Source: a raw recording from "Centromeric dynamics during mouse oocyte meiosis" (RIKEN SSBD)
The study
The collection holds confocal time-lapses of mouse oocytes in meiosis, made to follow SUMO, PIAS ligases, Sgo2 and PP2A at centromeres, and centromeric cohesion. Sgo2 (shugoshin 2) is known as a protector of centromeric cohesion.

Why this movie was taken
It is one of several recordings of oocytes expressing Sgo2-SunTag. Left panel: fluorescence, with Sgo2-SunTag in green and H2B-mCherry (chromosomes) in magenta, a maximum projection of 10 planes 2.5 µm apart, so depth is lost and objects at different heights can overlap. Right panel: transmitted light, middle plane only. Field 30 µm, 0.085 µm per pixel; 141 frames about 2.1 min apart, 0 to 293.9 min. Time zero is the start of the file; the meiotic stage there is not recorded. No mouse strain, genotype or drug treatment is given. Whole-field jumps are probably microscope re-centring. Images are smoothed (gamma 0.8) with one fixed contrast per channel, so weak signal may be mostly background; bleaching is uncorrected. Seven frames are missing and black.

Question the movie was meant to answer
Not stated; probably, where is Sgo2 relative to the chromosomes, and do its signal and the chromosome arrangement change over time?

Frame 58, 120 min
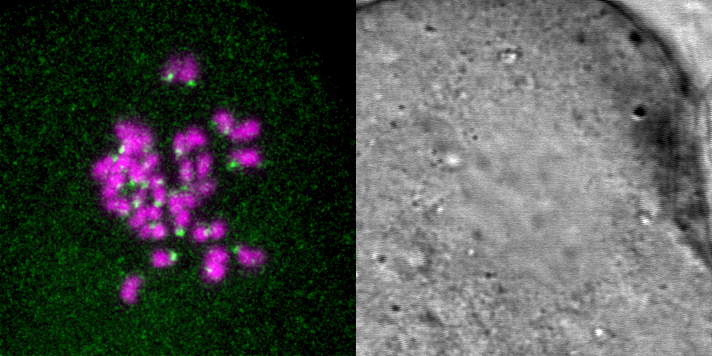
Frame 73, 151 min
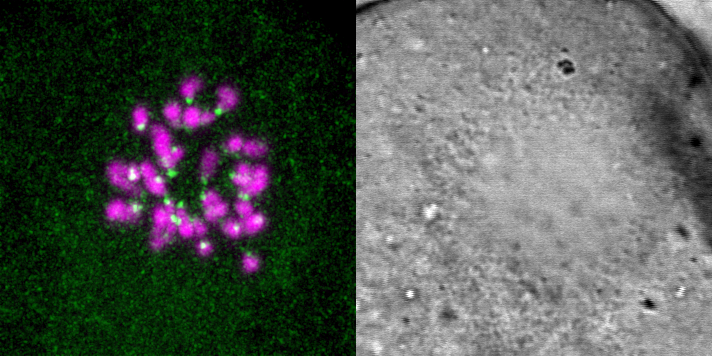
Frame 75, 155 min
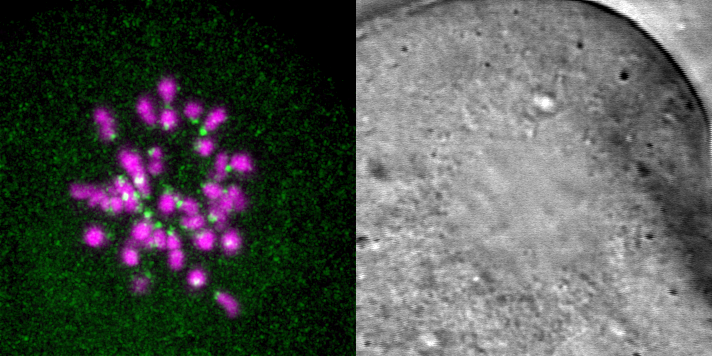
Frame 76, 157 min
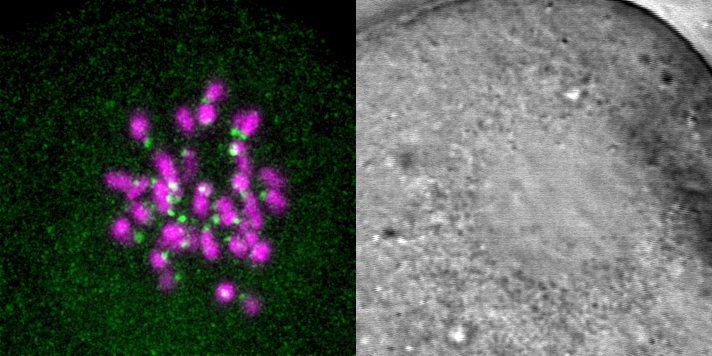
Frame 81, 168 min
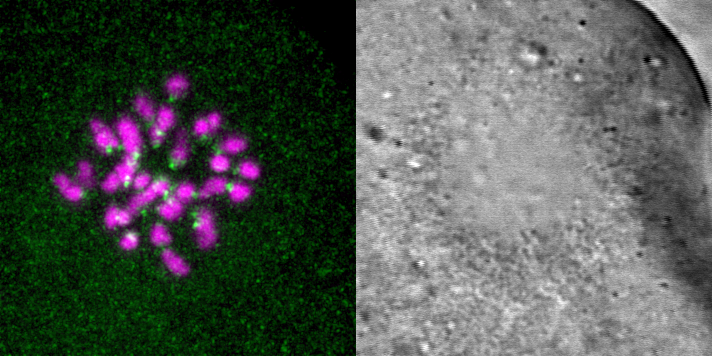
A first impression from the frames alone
Sgo2 stays on chromosomes that look like already separated single chromatids. Frames: from about 118 min roughly 30 or more bodies, mostly short rods, can be told apart, many with one Sgo2-SunTag focus at one end. The number does not rise later. Knowledge: 20 sister pairs are expected, and Sgo2 protects centromeric cohesin through PP2A. Inference: many sisters parted at or soon after anaphase I, and Sgo2 reloaded onto unpaired centromeres, so its presence is separated from working protection. The movie offers an internal test: the pole-leading chromosome isolated at about 15 min should be a dyad, so its H2B can be compared with the rods at 120 min. Splayed arms and projection could inflate the count.

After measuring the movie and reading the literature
Cohesion guardian still marks chromosomes that lost partners
In one mouse egg, and probably in three others, paired chromosome copies seem to come apart too early while the protein that normally guards the pairing still gathers on many of the single copies, which agrees with earlier work showing that this protein does not need paired copies in order to bind.

Tests that would settle this cannot be run here: kinetochores, Rec8, 3D stacks, and oocytes without the reporter.

The movie opens at anaphase I of a mouse oocyte. A few Sgo2-SunTag foci are visible at first, fade as the two sets part, and return when the remaining set opens at about 85-100 min. A similar off-on cycle is reported for spermatocytes (PMC2652116, abstract).

The reader's observation holds in this movie. The mass resolves into about 30 bodies in projection. Of 209 isolated rod sightings, 143 carry exactly one Sgo2 focus, 16 two and 50 none; with the green channel shifted, 198 carry none. On elongated rods 90% of foci lie near an end, as expected for a telocentric single chromatid. Sightings repeat a few outlying chromosomes.

The reader's H2B test also favours single chromatids. The chromosome isolated at 13-17 min reads 511-574 units, early meiosis II bodies about 209-221. Total H2B divided by a typical isolated body is 33-36, nearer 40 than 20. Projection could have produced part of this: a pair stacked in depth loses half its signal, and the isolated, convex bodies I could measure are a small, biased share. Bivalents in L19 read about three rods, not four, so the scale is not calibrated.

The three other movies also end in scattered rods, but Sgo2 was detected on a minority of rods in two of them: 58 of 158 in L13, 87 of 204 in L14, and 192 of 292 in L19. I therefore claim Sgo2 on many rods, not on every centromere. In L13 larger two-lobed bodies come first and small rods later, which shows the measurement can see dyad-like bodies.

The interpretation is partly supported. Single chromatids are likely (0.8 for the isolated bodies). Parting at or soon after anaphase I is not shown: the chromosomes are one mass from about frame 12 to 40, and in L13 small rods appear only after Sgo2 has returned. Failed protection is not shown either, because cohesin may already have gone. The cause is untested; a SUMO/PIAS perturbation and interference by the reporter (compare PMC3816256) both fit.

The central idea is in print: centromeric SGO2 is comparable on single and paired chromatids in human oocytes (PMC7617652). What is left is a live mouse illustration. Ding et al. 2018, the probable source, is known to me only by title and citations.

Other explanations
1. Intact dyads with splayed arms, or edge-on so that sisters stack in depth. For: a max projection would halve the H2B of a stacked pair and merge its two foci; bivalents were under-read. Against: small size persists as rods turn over many frames, total/body ratio 33-36, spacing of outliers 3-4 µm, and the larger bodies seen in L13. Probability about 0.2 for isolated bodies; surely true for a few.

Causes of the cohesion loss, none tested:
2. Perturbed SUMO/PIAS pathway. For: dataset topic, and PMC12436617 cites Ding 2018 for this need after anaphase I. Against: the record gives no treatment. About 0.45.
3. Harm from the bulky Sgo2-SunTag reporter. For: all four reporter movies show scatter, and PP2A-dead Sgol2 mRNA gave cohesion defects in wild-type oocytes (PMC3816256). Against: the fusion localises; no direct evidence that it is defective. About 0.35.
4. Imaging or culture damage, strain or age. About 0.2.

5. Ordinary anaphase II. Against: no segregation into two sets seen in the main movie; bodies are already many when the mass opens. Below 0.05.
6. Display, bleaching or spliced frames. Against: shifted-channel control, and the median body does not fall over time (it rises somewhat, unexplained). Below 0.05.

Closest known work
NEAREST, PMC7617652 (passages read): human oocytes. Centromeric SGO2 is comparable on single and paired chromatids in meiosis II, and cup association is independent of cohesion. Same: SGO2 on single chromatids. Differs: human, fixed. Left as new: only a live mouse view of Sgo2 returning to bodies that look parted.

PMC3816256 (passages read): mouse; PP2A-binding-dead Sgol2 leaves single chromatids at metaphase II and also disturbs cohesion in wild-type oocytes. Same: Sgol2 protein without working protection. Differs: mutant protein, CREST marker.

PMC5612927 (passages read): Mps1 inhibition gives single sisters before meiosis II through reduced Sgo2 localisation. Differs: Sgo2 reduced, not retained.

PMC12436617 (passages read): cohesin not robustly protected in metaphase II; single chromatids when separase is uninhibited; cites Ding 2018. Differs: separase mutants.

PMC8629431 (passages read): live mouse oocytes with single chromatids after Rec8 cleavage. Differs: CENPB/CENPC markers, not Sgo2.

PMC2652116 (not opened, abstract): in spermatocytes centromere proteins including Sgo2 are absent at anaphase/telophase I and reload later.

Ding et al. 2018: not opened; probable source.

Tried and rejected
Object count alone as proof: rejected, because projection moves it between about 23 and 32.

MI bivalents as an absolute H2B ruler: 600-900 units, total/bivalent mostly 14-20, about three rods rather than four, so it does not separate chromatids from dyads cleanly.

Total H2B at anaphase against meiosis II to judge bleaching: invalid, since the total rises as the mass spreads.

Box sums around the straggler at frames 3, 7 and 8 (615, 493, 570): replaced by watershed because of neighbours; the frame 4 box was misplaced and gave 0. Watershed also cut crowded anaphase I chromosomes into pieces as small as rods, so only whole stragglers were used.

Following true sister pairs: not done; 2 min steps, black frames and crowding make it unreliable.

